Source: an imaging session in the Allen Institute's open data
# A motor cortex neuron that earned water by regaining activity it lost when the task began

A mouse was given water whenever one chosen neuron in its motor cortex was active enough. For eleven minutes it did moderately well. Then the neuron's activity doubled, and the typical time needed to win a trial fell from about four seconds to under one. It looks as though the brain found the cell and drove it to new heights.

The rest period before the task changes that picture. The neuron had been more active while the mouse sat with nothing to do than it was, on average, even in the best stretch of trials. Starting the task cut its activity by more than half, and the late rise undid much of that cut. Dozens of other cells fell with it, though most recovered later and less, and the recovery came as the mouse changed the way it licked. In this session, success came with the partial return of activity that the cell already had.

## The circuit and the task

Layer 2/3 of primary motor cortex is a sheet of interconnected excitatory neurons, held in check by local inhibitory cells. It receives input from sensory cortex, frontal cortex and thalamus, and feeds the deeper neurons that send commands to the brainstem and spinal cord. A brain-computer interface gives one of these cells a job: the experimenter makes reward depend on that "conditioned neuron" alone.

The animal was a 99-day-old female whose excitatory neurons made the calcium indicator GCaMP6s. A two-photon microscope imaged a single plane 0.83 mm wide and 150 µm deep, 30 times a second. Of 518 detected cells, 341 gave clear, distinct signals, and fractions below refer to these. Activity is given as ΔF/F, the rise in fluorescence relative to the cell's quiet baseline. It is a slow, indirect measure of firing. The recordings described here cover six minutes of rest, fifteen minutes of task and nearly four more minutes of rest. They lay between two 19-minute blocks in which small groups of cells were stimulated with light to map connections. The mouse sat head-fixed in a tube and could not run, but its other movements at rest were not measured.

Each trial began with a water spout withdrawing and a sound. Whenever the conditioned neuron's brightness exceeded a threshold, the spout stepped closer, faster for brighter signals. If it arrived within ten seconds, a lick released water. After a reward the neuron had to fall quiet, and the next trial began about two seconds later. The mouse succeeded on 75 of 87 completed trials. It seemed to know the routine, since even in the first ten trials it typically licked within 0.1 s of the spout's arrival. The experimenter nearly halved the spout's sensitivity during those first trials and lowered it again around trial 82, so trials 11–81 give the fair comparison of performance.

Other work with this task shows that mice usually improve within tens of trials, and that the conditioned neuron increases its activity more than most surrounding cells. Local connections also change, especially those of cells active before the trial starts (Daie and colleagues, 2026, bioRxiv preprint). The measurements that follow come from this one session.

## The task turned the conditioned neuron down

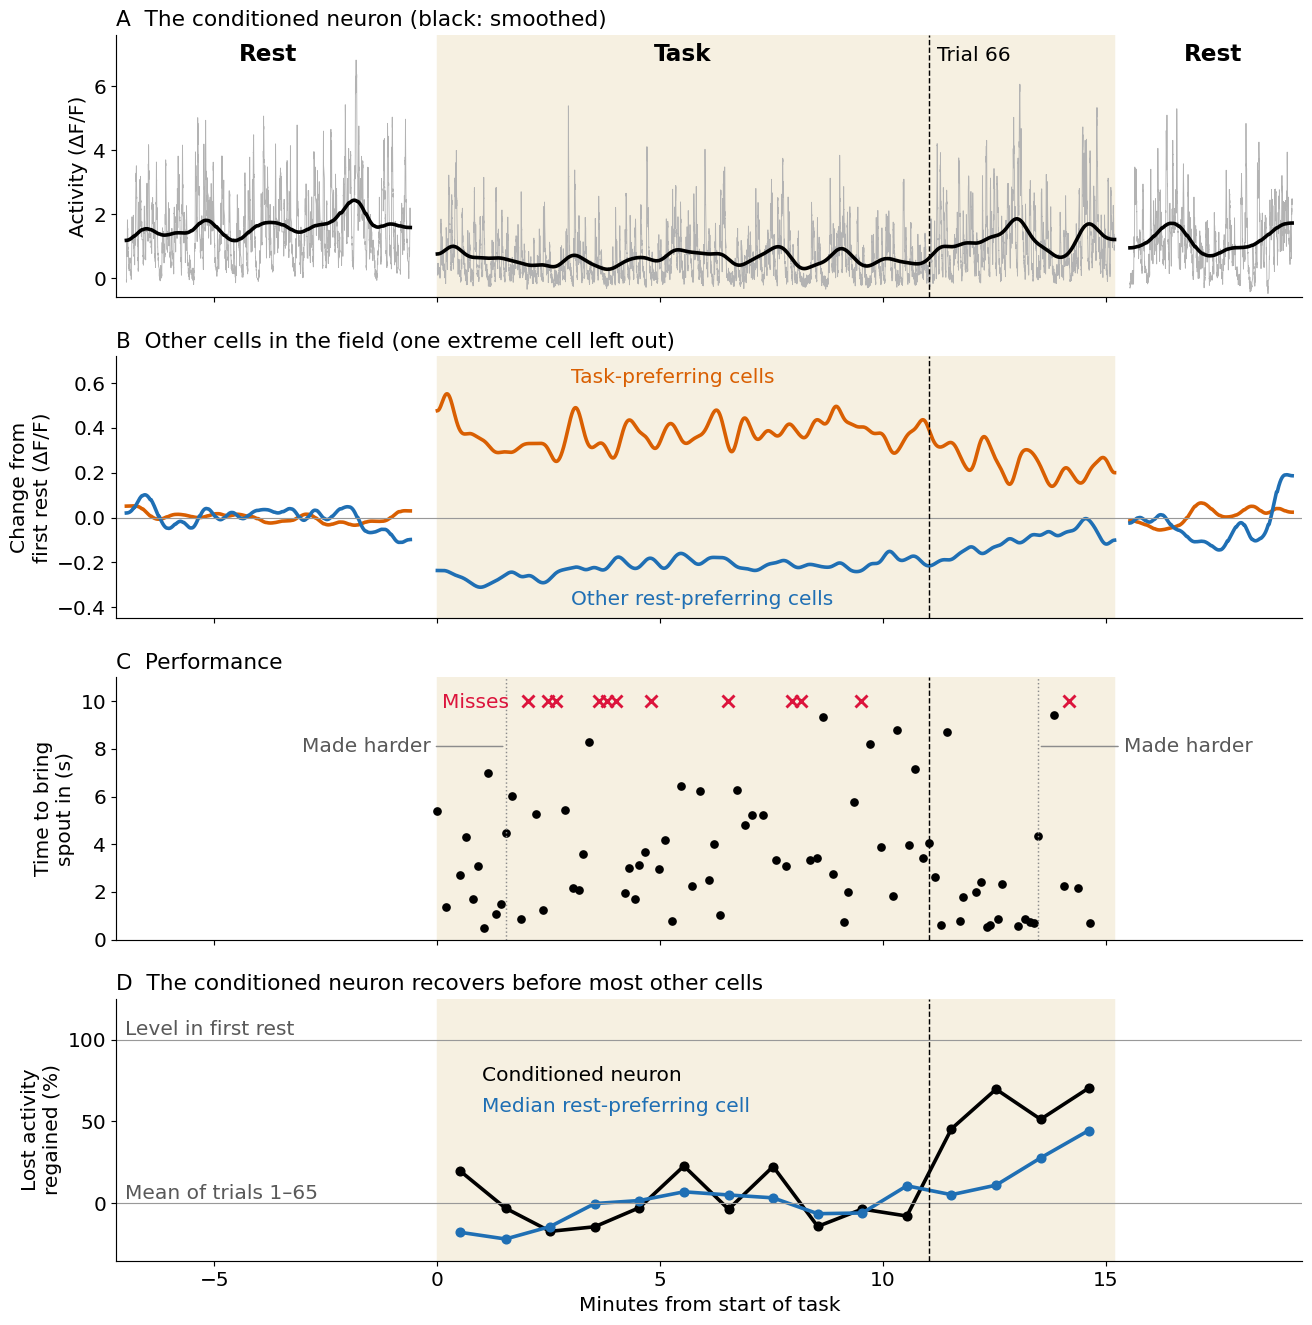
At rest the conditioned neuron fired burst after burst, averaging 1.46 ΔF/F (panel A). It had not merely been picked during a lucky spell, since it stayed as active for the five minutes of rest after it was chosen. It dropped within the first minute of the task and averaged 0.60 over trials 1–65. This was one of the largest falls among all 341 cells. Around trial 66 it stepped up, to 1.26 for the remaining trials, and it stayed at 1.22 in the final rest, when there was nothing to earn. It spent 81% of the first rest above the threshold for moving the spout, 37% of the early task and 61% of the late task.

Performance followed the cell (panel C). In trials 11–65 the mouse succeeded 44 times out of 55, and the median trial took 4.2 s, counting misses as ten seconds. In trials 66–81, with the same settings, it succeeded 16 times out of 16 in a median of 0.9 s. The mean time fell from 5.2 to 1.8 s, and rewards rose from 4.6 to 6.5 per minute. In the last six trials, with a less sensitive spout, they fell to 3.4 per minute.

The neuron's fall was part of a wider exchange (panel B). When the task began, 83 cells (24%) became less active and 86 (25%) became more active. Leaving aside the conditioned neuron, the rest-preferring cells halved their activity, from 0.51 to 0.26. The task-preferring cells nearly tripled theirs, from 0.23 to 0.65. By the final rest, 71 of the 83 and 82 of the 86 had swung back. A fading indicator or a steadily drifting focus would not reverse in this way.

Rest and task therefore favour different sets of excitatory cells within the same patch of cortex. A likely mechanism is that inputs related to expectation and mouth movement drive one set, which recruits inhibitory neurons that hold down the other. Withdrawal of an excitatory input present at rest would look the same, and no inhibitory cells were recorded. Either way, the cell chosen to control reward was on the losing side.

## Resting activity would have won trials, but not more water

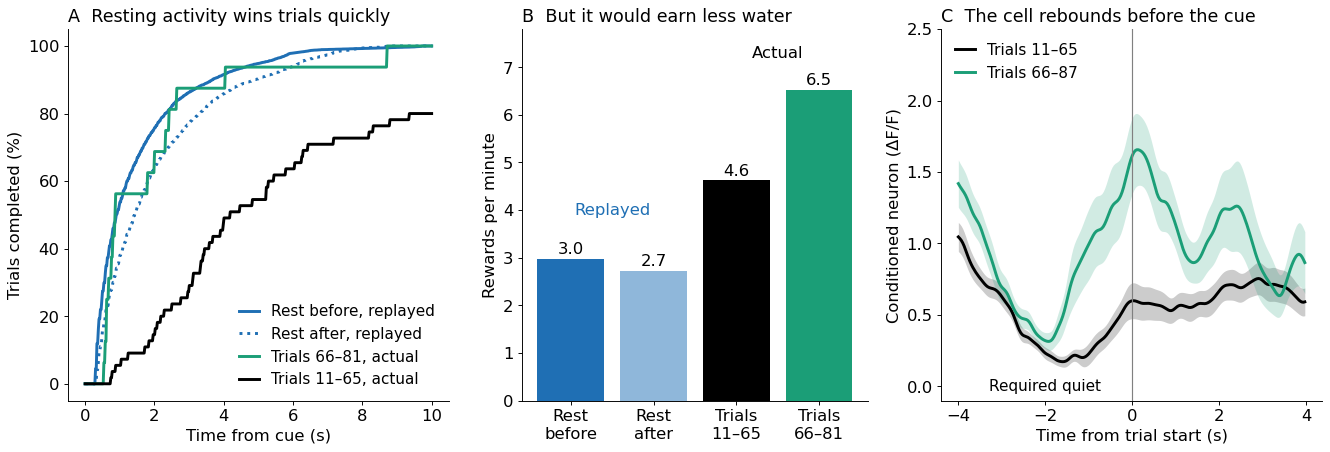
The spout obeyed a simple rule, so one can ask what the resting neuron would have earned. A reconstruction of that rule, with a delay of about half a second between cell and spout, reproduces the outcome of 86 of the 87 real trials. Fed the neuron's activity from the first rest, it succeeds on every trial, in a median of 1.0 s (panel A). Activity from the final rest also always succeeds, in 1.5 s. Both are well ahead of the 4.2 s that the mouse managed through most of the session. This was possible because the threshold had been set well below the cell's median resting brightness, where the published protocol places it. The circuit did not need to produce an unusual amount of activity.

But the task also demanded silence, and the resting neuron was seldom quiet. In the replay it keeps the next trial waiting for about 18 s after each reward, and so earns only about three rewards a minute, fewer than the mouse obtained before it improved (panel B). The replay leaves out any quieting of the cell by drinking. The real neuron paid a smaller form of this cost: as its activity rose, the mean gap from reward to next trial grew from 5.7 s in trials 11–65 to 8.0 s afterwards. The best trials combined strong bursts with enough pauses to let the next trial begin.

The late activity was not simply a response to the cue. On trials following a reward, the neuron was already above threshold when the trial began in 67% of late trials, against 32% in trials 11–65. Of the ten late trials finished in under 1.2 s, nine began that way. The cell dipped two seconds before the start, as the rules demanded, and then climbed (panel C). That climb resembles preparation, but the resting neuron was back above threshold just as often after its own quiet spells, with no cue coming. Ordinary bursting, combined with the rule for starting trials, can produce most of the ramp.

There is a hint of useful timing. In trials 66–81 the real cues gave a median completion time of 0.7 s in the reconstruction, against 1.7 s for cues slid to arbitrary moments (p = 0.01). But the mean time showed no clear advantage, and the effect vanished when the last six trials were included.

## Many cells recovered, but the conditioned neuron was ahead of most

The conditioned neuron's late rise was the seventh largest in the field, but it was not alone. Over trials 66–87, 67 of the other 82 rest-preferring cells rose as well. Their mean went from 0.26 to 0.39, recovering about half of what the task had taken, although five cells supplied half of that gain. Over the same trials, 65 of the 86 task-preferring cells declined. Across the whole field, the more a cell preferred rest, the more it tended to gain late in the task (rank correlation 0.44).

The timing differed, however (panel D of the first figure). The conditioned neuron doubled its activity from the minute before trial 66 to the minute after. Only half of the other rest-preferring cells rose between those minutes, as chance would give, and apart from one cell's enormous burst their mean barely moved. During the best trials, 66–81, the conditioned neuron had regained about two thirds of its loss and the median rest-preferring cell little more than a tenth. About a quarter of the group kept pace with it. The median cell made most of its recovery in the last two minutes of the task. The early rise of a minority fits the published picture of a change concentrated in a few cells.

Two simple explanations fall short. The neuron did not rise merely because less time was spent licking: in periods at least two seconds after any lick, it still went from 0.54 to 1.39. Nor had the animal stopped attending. In trials 66–81 it met the arriving spout in 0.08 s, exactly as before, and the cells that responded to trial start responded as strongly late (0.32) as earlier (0.29).

The circuit thus moved part of the way toward its resting pattern while the mouse went on performing. A change in a broadly distributed input, such as a signal of thirst or urgency, could explain that slow shift, although it remains a guess. The conditioned neuron may be unusually sensitive to such an input, or it may have received an extra drive of its own.

## Drinking excites some cells and suppresses others

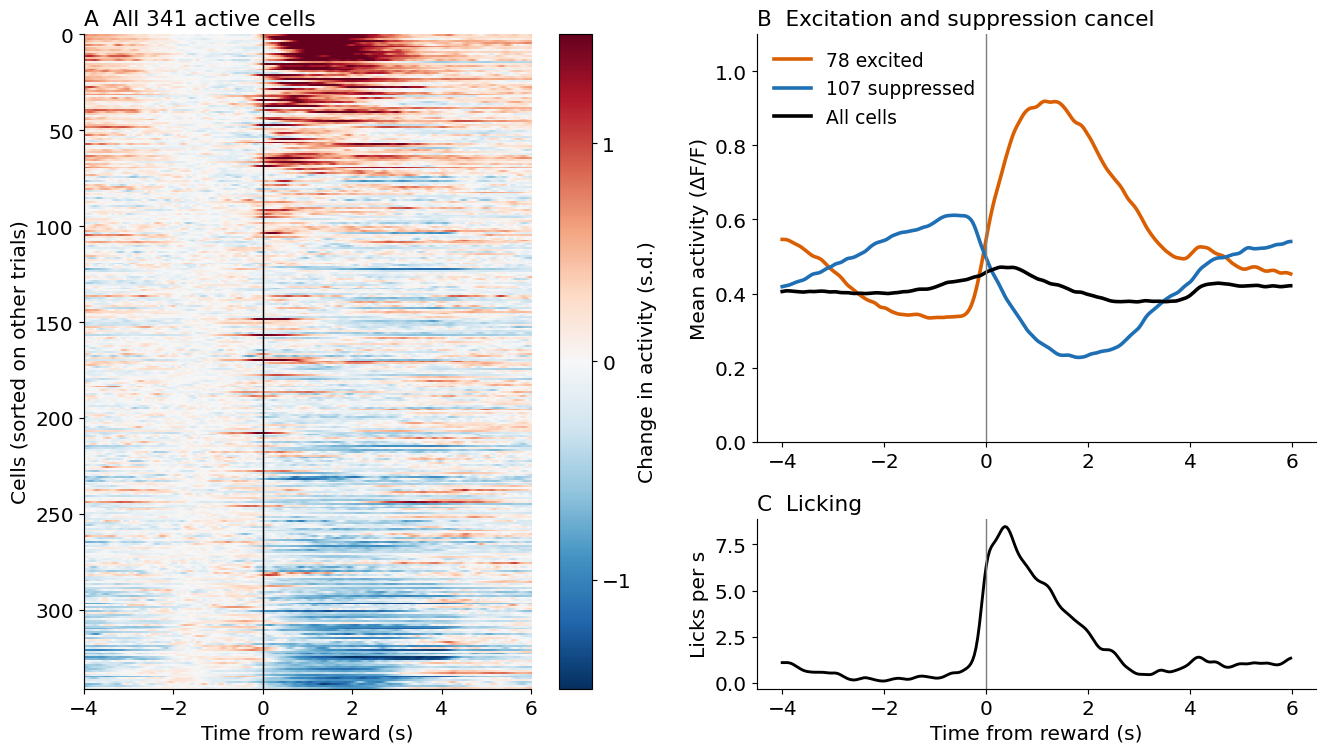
Within each trial, a faster exchange took place. In the two seconds or so after reward, 78 cells (23%) became more active than they had been while waiting, and 107 (31%) became less active. Among strong responses the two signs were equally common, with about 50 cells each. The excited cells went from 0.35 to 0.86 and the suppressed cells from 0.56 to 0.25. The two effects nearly cancelled, so the population mean was 0.41 while waiting and 0.42 while drinking. A recording that summed these cells would have missed most of what happened.

Part of the fall is simply the end of activity tied to waiting. The start of a trial excited 52 cells (15%), and 33 of them were among those that fell during drinking. But the fall went further than that: 77 of the 107 suppressed cells dropped below their own average in both rest periods. It also belonged to the cells themselves, since 103 of them fell even with no allowance for the glow of surrounding tissue.

Much of the pattern accompanied licking whether or not new water came. During 46 bouts of unrewarded licking, 65 of the excited cells rose and 85 of the suppressed cells fell. The pattern across all cells resembled the rewarded one (correlation 0.70), though it was weaker, as were the bouts. These cells probably follow licking, or the movements and sensations that come with it, and shared inhibition may keep the total level.

This brief suppression is largely distinct from the minutes-long suppression by the task. Fewer than half of the rest-preferring cells were suppressed by drinking, not far from the proportion in the field as a whole. At least two influences, on different time scales, appear to decide which cells are active.

## An ensemble tied to premature licking fell away as performance improved

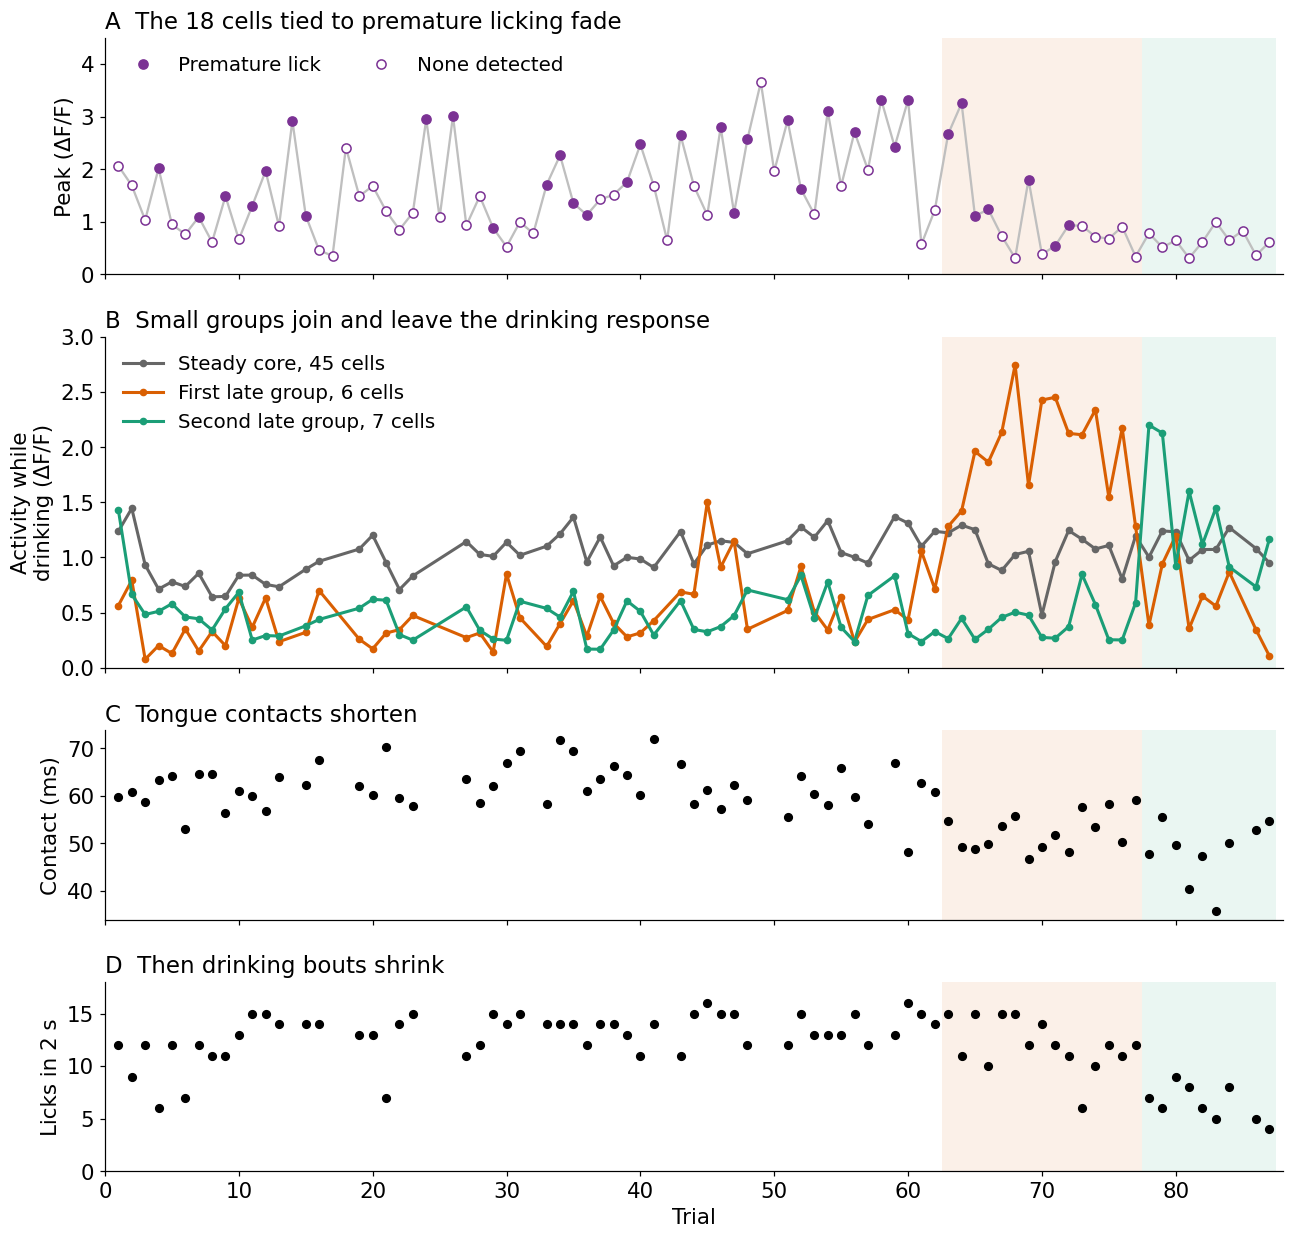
Eighteen cells fired together in large bursts when the mouse licked at a spout that had not yet arrived. In ten clear bouts of such premature licking they rose by 1.8 ΔF/F. They rose by only 0.4 at rewarded licking and 0.3 at other unrewarded bouts. They were nearly silent at rest. They also burst on some trials with no detected premature lick, perhaps when the tongue missed the spout. Their preference suggests a long or effortful reach of the tongue, or a body movement that goes with it. Neurons in the tongue and jaw region of mouse motor cortex are known to distinguish licks by direction (Mayrhofer and colleagues, 2019, Neuron), but this task is usually run over the forelimb region, so a movement of the paws is also plausible.

This ensemble was at its strongest just before the improvement, and then it all but stopped (panel A). Its peak exceeded 1 ΔF/F on 44 of the 55 trials from 11 to 65, but on only 2 of the last 22. Premature licks occurred on 27 of those 55 trials and on none after trial 72.

Faster trials leave less time to be impatient, so some of this decline could be a result of success. Yet among trials that lasted more than two seconds, the ensemble's median peak still fell from 1.7 to 0.8. It is tempting to think that straining for the spout held the conditioned neuron down, and that the mouse did better once it stopped. But across trials 11–65 the size of the ensemble's bursts was unrelated to the neuron's activity (rank correlation −0.04), and the two changed too close together to say which came first.

## Cells keep their sign, but small groups come and go

Whether a cell was excited or suppressed by drinking hardly changed. Of the 185 responsive cells, 98% kept the same sign in both halves of the session. The level of activity during drinking was less stable: 40 of the 78 excited cells waxed or waned over runs of trials more than chance allows. The pattern across cells correlated at 0.90 between alternate trials, but at 0.75 between the first and second halves.

Some changes were striking (panel B, shaded stretches). A core of 45 cells that fired together during drinking held a mean of 1.05 to 1.10 from trial 11 to the end. Around trial 63, six other cells nearly quadrupled their activity during drinking, from 0.51 to 1.97, and kept it up for about two and a half minutes. At trial 78 they dropped back to 0.60, and seven different cells abruptly tripled theirs, from 0.41 to 1.36, while also becoming more active before the reward. Almost any stretch of trials contains a few cells that double their activity, but these two switches were the largest, and cells picked using half of the trials showed them in the other half.

Each switch had a counterpart in the tongue. With the first, contacts with the spout shortened from 62 to 52 ms (panel C). With the second, the number of licks in the two seconds after reward halved, from 12 to 6 (panel D), and the interval between licks shortened from 126 to 111 ms. The steady core took no notice of that halving, so it seems to mark the act of drinking more than the count of licks.

Optical changes are an unlikely cause. The background level of the whole image did drop suddenly at trial 45, but that was minutes before either switch, and the quiet baselines of these cells changed little compared with their responses. The mouse may have shifted its posture or its way of drinking, with each way bringing in a few cells of its own. Two coincidences cannot rule out spontaneous drift or plasticity.

## What was learned?

Between about trials 63 and 67, several things happened together. Tongue contacts shortened, a new group of drinking cells appeared, the premature-licking ensemble faded, and the conditioned neuron rose. Most other rest-preferring cells followed over the next few minutes. The improvement in performance was real, and it came with changes across the circuit and in the animal.

There are three readings. Reward may have strengthened the drive to the conditioned neuron and a few partners, which would explain their head start. The mouse may have discovered that a different way of waiting brought the spout faster, which would be learning by choosing among states the circuit already had. Or, after more than fifty rewards, it may have become less thirsty, so that the suppression weakened and success followed as a side effect. Prompt licking through the best trials favours some form of learning. The shrinking bouts of the last ten trials, and the slower licks on the final few, suggest that thirst was waning by the end. One transition in one mouse cannot separate these readings, and changes in local connections were not examined here.

What the session does show is that a conditioned neuron can double its activity, and rank among the most changed cells in the field, while its average stays below what it was before the task began.

